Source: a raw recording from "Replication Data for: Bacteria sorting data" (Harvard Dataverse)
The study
Group A Streptococcus bacteria are carried by flow through a DLD device (device 1), a microfluidic pillar array that sorts particles by effective size. The deposit holds videos and images of bacteria inside the device and in batch.

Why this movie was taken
It is one of several short clips of passages along pillar rows, cropped by the authors to about two rows, apparently in the section with the first critical diameter (inferred from a label). Flow runs left to right. Large fixed circles are pillars; small moving objects are inferred to be bacteria or clusters. The species is non-motile, so movement is passive; whether they were alive is not recorded. Top: transmitted light (probably brightfield), 40X according to the file name. Bottom: the same frames, lightly smoothed, with static background and pillar vibration subtracted; mid-grey is no change, dark and bright are optical contrast, and faint pillar outlines or ripples are artefacts. No fluorescent marker or stimulus is recorded. All 93 frames of the clip are shown; frame interval, scale, strain and flow rate are unknown. The source is JPEG-compressed and enlarged 2x.

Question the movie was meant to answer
What path does a bacterium or cluster take relative to the pillar rows, and how do its position and orientation change as it passes the pillars?

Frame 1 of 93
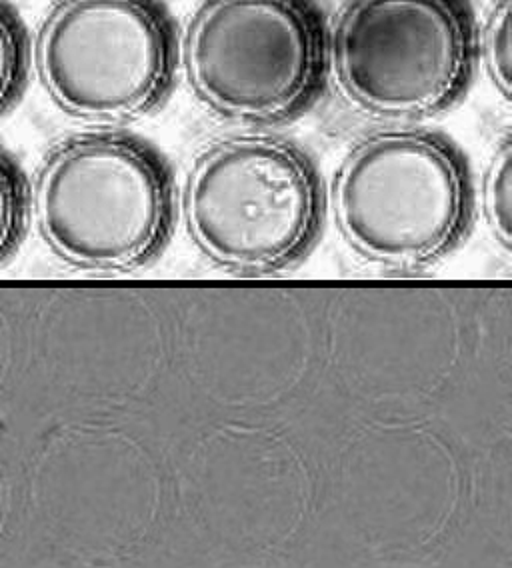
Group A Streptococcus is a non-motile, roughly spherical coccus a little under a micrometre across. It is known to divide in successive parallel planes, and daughters that stay joined by wall material form pairs and chains. The cells being sorted can therefore be short or long, stiff or bent, or clumped, although each coccus is about the same size. Here the flow carries them left to right through a pillar array.

In DLD arrays generally, flow is laminar and each gap is divided into streams. A particle whose effective radius keeps its centre within the stream next to a pillar slips between rows (zigzag), while a larger one is pushed out of that stream and stays with its row (bump) [PMC7770818]. For a chain, effective size depends on orientation: aligned with flow it may act nearly as narrow as one coccus, while tumbling or lying across the flow it acts larger. The movie tests which path a cell or cluster takes and how it turns.

A weak, oblique, elongated contrast lies on the upstream shoulder of the first complete lower-row pillar and is probably a cell or cluster, perhaps out of focus. Residual pillar-edge signal is similar in strength, so one frame cannot settle this. A trace of contrast at the lane's upstream end could be a second arrival.

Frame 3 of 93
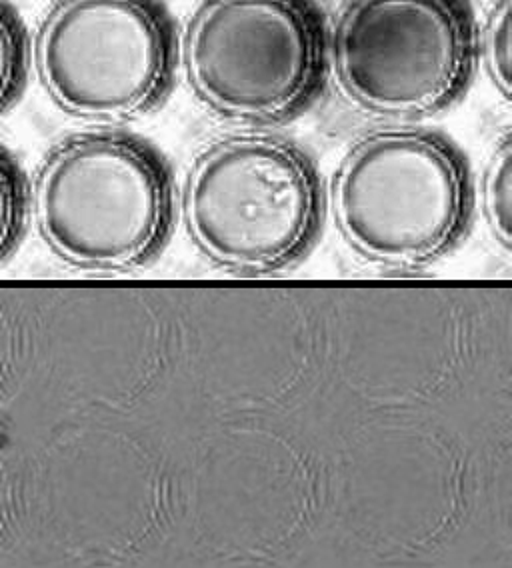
A bacterium or small cluster is probably now being carried into view at the upstream end of the lane, hugging the downstream shoulder of the lower-row pillar that is cut off there. A compact dark patch has appeared where there was only a trace of contrast. It is stronger than the pillar-edge ripples, which appear around every pillar at once and so reflect vibration. This favours an arriving object over residual edge signal.

A much fainter arc beside it, toward the lane's middle, may be only an optical fringe and cannot be counted as a second cell. Most of the object may still lie outside the view, so neither its length nor its orientation can be read. Its place near the pillar matters because in DLD arrays a particle leaving a pillar's shoulder can either follow the stream down behind that pillar or be carried on above the next one in the row. It has not yet reached that choice in view.

Ahead of it, the weak elongated contrast on the first complete pillar's shoulder has moved downstream toward the crest. That supports its being another cell or cluster carried by the flow, though its signal is close to the ripples.

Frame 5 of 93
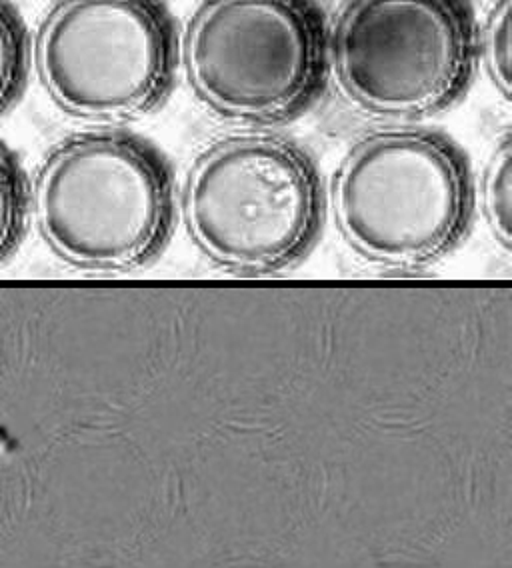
A joined pair, short chain or small clump of streptococci is now entering the lane along the shoulder of the cut-off lower-row pillar. The compact patch that came in first has moved downstream, and a second dark part has entered behind it, toward the lane's middle and touching it. This favours one object over two independent cells and makes residual edge signal unlikely. The faint arc seen beside the first patch has gone, as expected of an optical fringe and not of a cell. The bright fringe now beside the parts is probably out-of-focus optical contrast too, so each patch need not be a single coccus.

The visible part lies obliquely, with its leading end tilted down toward the space behind that pillar, roughly parallel to the pillar's surface. Shear near a wall generally turns an elongated particle toward the local flow direction, which could explain this tilt. Its advance over these frames is small, as would fit the slower fluid close to a pillar. The trailing end still touches the view's edge, so its full length is unknown, and a downward tilt alone does not show that it will zigzag.

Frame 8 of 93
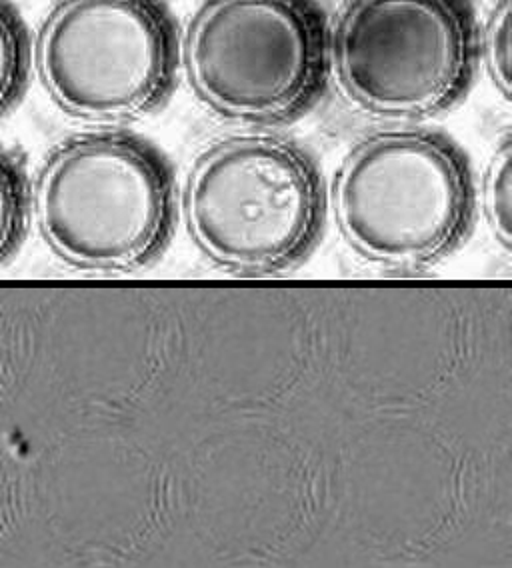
The streptococcal pair or short chain is now wholly in view. It is being carried off the shoulder of the cut-off pillar into the space before the next lower-row pillar, rotating as it goes. Its two dark parts keep a nearly constant spacing, which supports a joined, fairly stiff object over this interval, and nothing longer trails behind; the optics still do not allow a count of cocci.

The upper, trailing part advances further than the lower, leading one, so the axis steepens and now lies more across the flow. Shear probably explains this: the end nearer the lane's middle sits in faster fluid. Streamlines bending around the pillar could add to the turn. Shear therefore does not simply align the object with the flow here; it keeps it turning.

The object as a whole moves mainly downstream with only a slight drop, slowing a little as the flow widens beyond the pillar. It still lies below the crest of the next pillar, so it must rise to bump or sink to zigzag, and neither has happened yet.

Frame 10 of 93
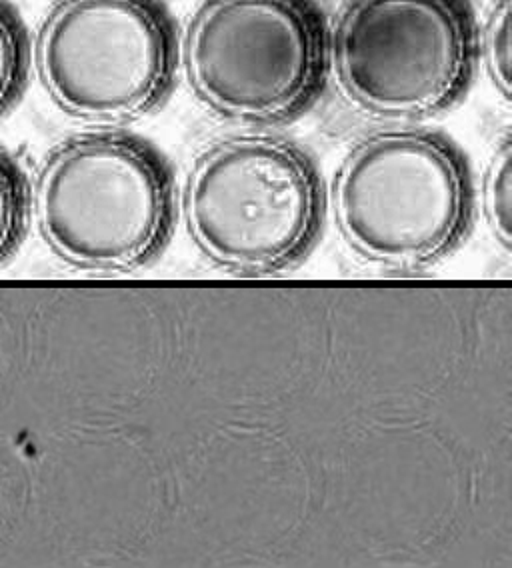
The streptococcal pair or short chain is drifting across the mouth of the gap between the cut-off pillar and the next lower-row pillar, and its rotation has nearly stopped. Its two dark parts now advance by similar amounts, with the lower one perhaps slightly ahead, so the axis stays steep and oblique instead of continuing to swing across the flow. Both parts are probably in fluid of similar speed here, because shear should weaken away from the pillar wall. An orientation-dependent pause in tumbling is also possible, as elongated particles in shear generally turn unevenly.

The parts keep their spacing, still consistent with a joined, fairly stiff object. The upper part has become darker and more distinct, probably from a change in focus or tilt, not growth. The object sinks only marginally while moving downstream, and its lower end is nearing the next pillar's upstream shoulder. It has not been drawn down into the gap, but it has not risen either, so bump and zigzag both remain open.

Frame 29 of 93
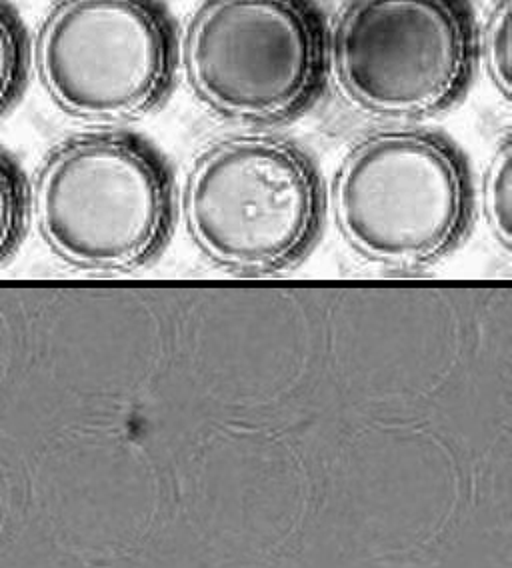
The streptococcal pair, short chain or clump has passed above the first complete lower-row pillar, so it stayed in its lane here. It rose from below the crest, cleared it closely, and now lies on the downstream shoulder, dipping slightly. This one passage fits bumping, but zigzagging particles in DLD arrays also pass several pillars before changing rows, so the mode remains open.

Its advance sped up towards the crest and eased beyond it, as expected when flow squeezes through a narrow gap. Its upper part looked bent or hooked on entering the approach, which may mean more than two cocci or a change of tilt. The two parts then became stacked nearly across the flow, probably turned by shear and streamline curvature. That posture could increase its effective size, but pillar-edge optics then blurred the parts together, so orientation at and beyond the crest is uncertain.

The fainter object ahead has crossed above the next pillar and widened its lead, taking fewer frames to cover each pillar spacing. It is probably another cell or cluster at a different depth, in faster fluid.

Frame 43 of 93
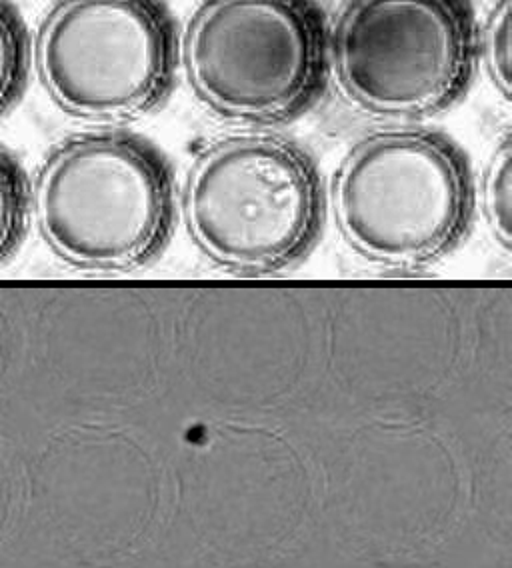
The streptococcal pair, chain or clump has crossed a second gap without being drawn down through it, and is now rising onto the upstream shoulder of the second complete lower-row pillar. It sank slightly after leaving the previous pillar, was lowest near mid-gap, then climbed while advancing fairly steadily. This dip and rise probably follows streamlines spreading into the gap and converging again. Two successive pillars passed on the same side would fit bumping, but it has not cleared this crest, and a longer zigzag cycle remains possible.

It came clear of the pillar edge already obliquely elongated with its upper end leading, and held a similar tilt across mid-gap. That end trailed earlier, so the object turned through the cross-flow posture around the previous crest, where shear should be strongest. It then became compact and rounder, perhaps by tipping partly end-on or folding; defocus could also hide its length.

The fainter object moved ahead faster and has now ridden over the crest of the third complete pillar, on the same side of the row.

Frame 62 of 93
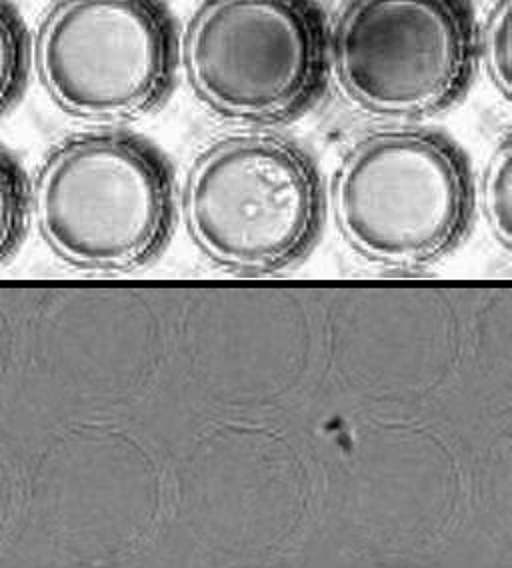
The streptococcal pair, short chain or clump has cleared the second complete lower-row pillar and entered the third gap, again without being drawn down. Relative to the row it sits at almost the same height as one pillar spacing earlier. This lack of net sideways drift strengthens the case for bumping, although a long zigzag cycle is still possible.

The object moved quickly past the crest, then at roughly half that pace as the flow widened into the gap. It lay nearly along the flow at the crest and emerged as two joined parts, lower end leading. The upper part then advanced slightly faster while the lower sank a little, steepening the axis as in the first gap. In the second gap the upper end led instead, so successive gaps do not show the same posture: the object has probably made about half a turn over two pillar spacings, always in the sense expected from slower fluid at the lower pillars. Its compact look just before this crest leaves tipping out of the plane possible. The two parts have since become less round and less alike, through tilting, a depth change or bending.

The fainter object ahead dipped into the fourth gap, rose again and left the view, also never drawn between the pillars. Another faint object, possibly a cell out of focus, drifts beside the first complete upper-row pillar.

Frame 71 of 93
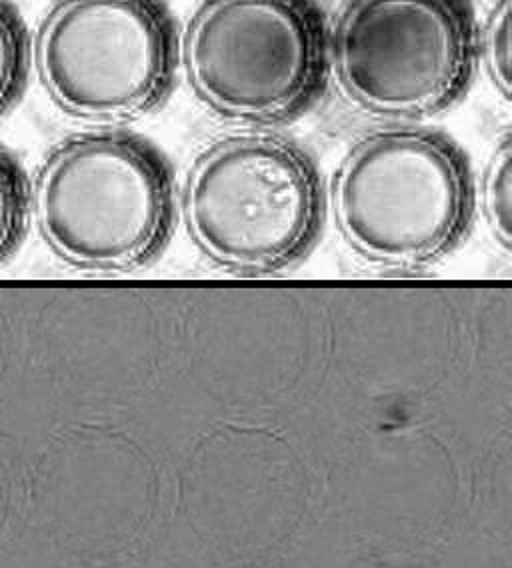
The streptococcal pair, short chain or clump has risen out of the third gap and is now squeezing over the third complete lower-row pillar, just short of its crest. It has again stayed on the upper side, with no sign of being drawn down between the pillars. Three pillars met this way further favour bumping, though a zigzag cycle longer than the view cannot be excluded.

Its lower end led at first. The upper end then caught up, so the object stood across the flow, and moved ahead during the climb, a turn of roughly 70 degrees in nine frames. It met the first complete pillar in a similar, nearly cross-flow posture, but met the second with its upper end already leading and passed it nearly along the flow. The turn is thus in the same sense each time, supporting shear from the pillar wall with the outer end in faster fluid, but the posture differs from one pillar to the next. The whole object sped up into the constriction, where the turn was fastest.

Its two parts kept similar spacing while turning, consistent with one joined body. Their present flattened and blurred look coincides with the pillar edge, so bending cannot be inferred.

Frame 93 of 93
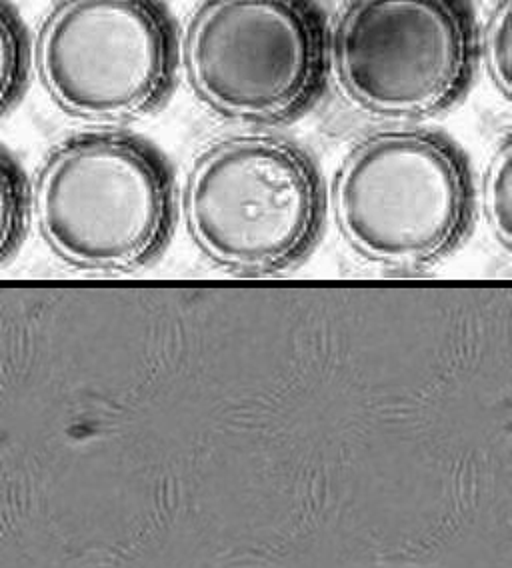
The tracked streptococcal pair, short chain or clump has left the view while rising toward the cut-off fourth lower-row pillar. It cleared the third pillar, lay lower in the fourth gap, and climbed again with its upper end leading. Its turning nearly stopped after the crest, and it crossed the gap at a steady oblique tilt, probably because shear is weaker there. Its outline changed from sharply bent, with three apparent parts, to nearly straight within a few frames, so the joint may flex, although tilt or focus could also do this. It was never drawn between pillars, so the visible path fits bumping, although its passage over the fourth pillar is unseen and a long zigzag cycle remains possible.

A second elongated object, probably a pair or short chain, has entered the same lane. It is climbing the first complete pillar's upstream shoulder, short of the crest, and its advance about doubles as the flow narrows. Starting oblique with its upper end leading, it turns toward the flow direction, as expected if shear pushes its outer end ahead. Such alignment could reduce its effective size, but pillar-edge blur makes its final angle uncertain, and the clip ends before its path is decided.

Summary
Group A Streptococcus cannot swim, so laminar flow sets both its path and its turning. In DLD arrays, objects small enough to stay in the stream beside a pillar eventually slip between rows, while larger ones are displaced and keep to their row [PMC7770818]. A joined pair, short chain or small clump entered along the cut-off lower-row pillar (frames 3–8). It passed above the first complete pillar by frame 29, crossed the second gap around frames 33–41, had cleared the second pillar by frame 62, and was climbing the third at frame 71. It left the view by frame 93, rising toward the fourth. In each gap it sank slightly and slowed, then rose and sped up over the pillar, probably following streamlines that spread and converge. It kept turning in one sense, mostly near the crests, probably driven by shear at the lower pillars. A fainter object, on the first complete pillar's shoulder in frame 1, travelled ahead of it faster, passed all three complete pillars on the same side and left around frame 55. A second elongated object was climbing the first complete pillar at the end. Frame interval is unknown, so real speeds are not available.

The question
Partly answered. The tracked object stayed above three successive complete lower-row pillars and was never drawn between them, returning to almost the same height relative to the row after each (frames 29, 62, 71 and the later exit). This fits bump motion, but a zigzag cycle longer than the view cannot be excluded. Its orientation differed from gap to gap: the lower end led in the first (frames 5–18), the upper end in the second (frames 32–42), the lower end entering the third (frames 50–64) and the upper end in the fourth (frames 76–90). It stood across the flow near the first pillar (around frame 22) and while climbing the third (around frame 67), and lay nearly along the flow over the second (frames 47–49). That is about half a turn in two pillar spacings. Pillar-edge blur hides detail at the crests, and tipping out of the plane is possible where the object looked compact (frames 43–46). The faint object also kept to the upper side throughout; the second elongated object's path is undecided (frame 93). So few passages cannot show whether orientation determined the path.

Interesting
1. The object met alternate pillars in different postures: nearly across the flow at the first and third, nearly along it at the second. Its effective size could therefore change from pillar to pillar, yet it kept its row. Moderately sure of the half turn in two spacings, unsure that rotation is locked to the pillars; in a companion clip a longer object turned in the same sense but less regularly. Test: high-speed tracking of angle over many pillars, chain lengths and flow rates, compared with simulated rigid rods.

2. The two parts stayed together at similar spacing, but the outline went from sharply bent to nearly straight in the fourth gap (frames 80–87), so the object may flex at a joint and hold more than two cocci. Moderately sure the parts are joined; the bend may be tilt or defocus. Test: wall or membrane staining to count cocci and measure bending, with increasing flow to look for breakage.

3. The fainter object crossed the second gap near frame 15, at almost the same lateral position as the tracked object, yet covered each pillar spacing in about 16–19 frames against about 20–29. Cells may ride at different depths, and depth could affect speed and sorting. This is tentative, because size and focus were not measured. Test: track cells in three dimensions, or stepwise in focus, and relate depth to speed and path.

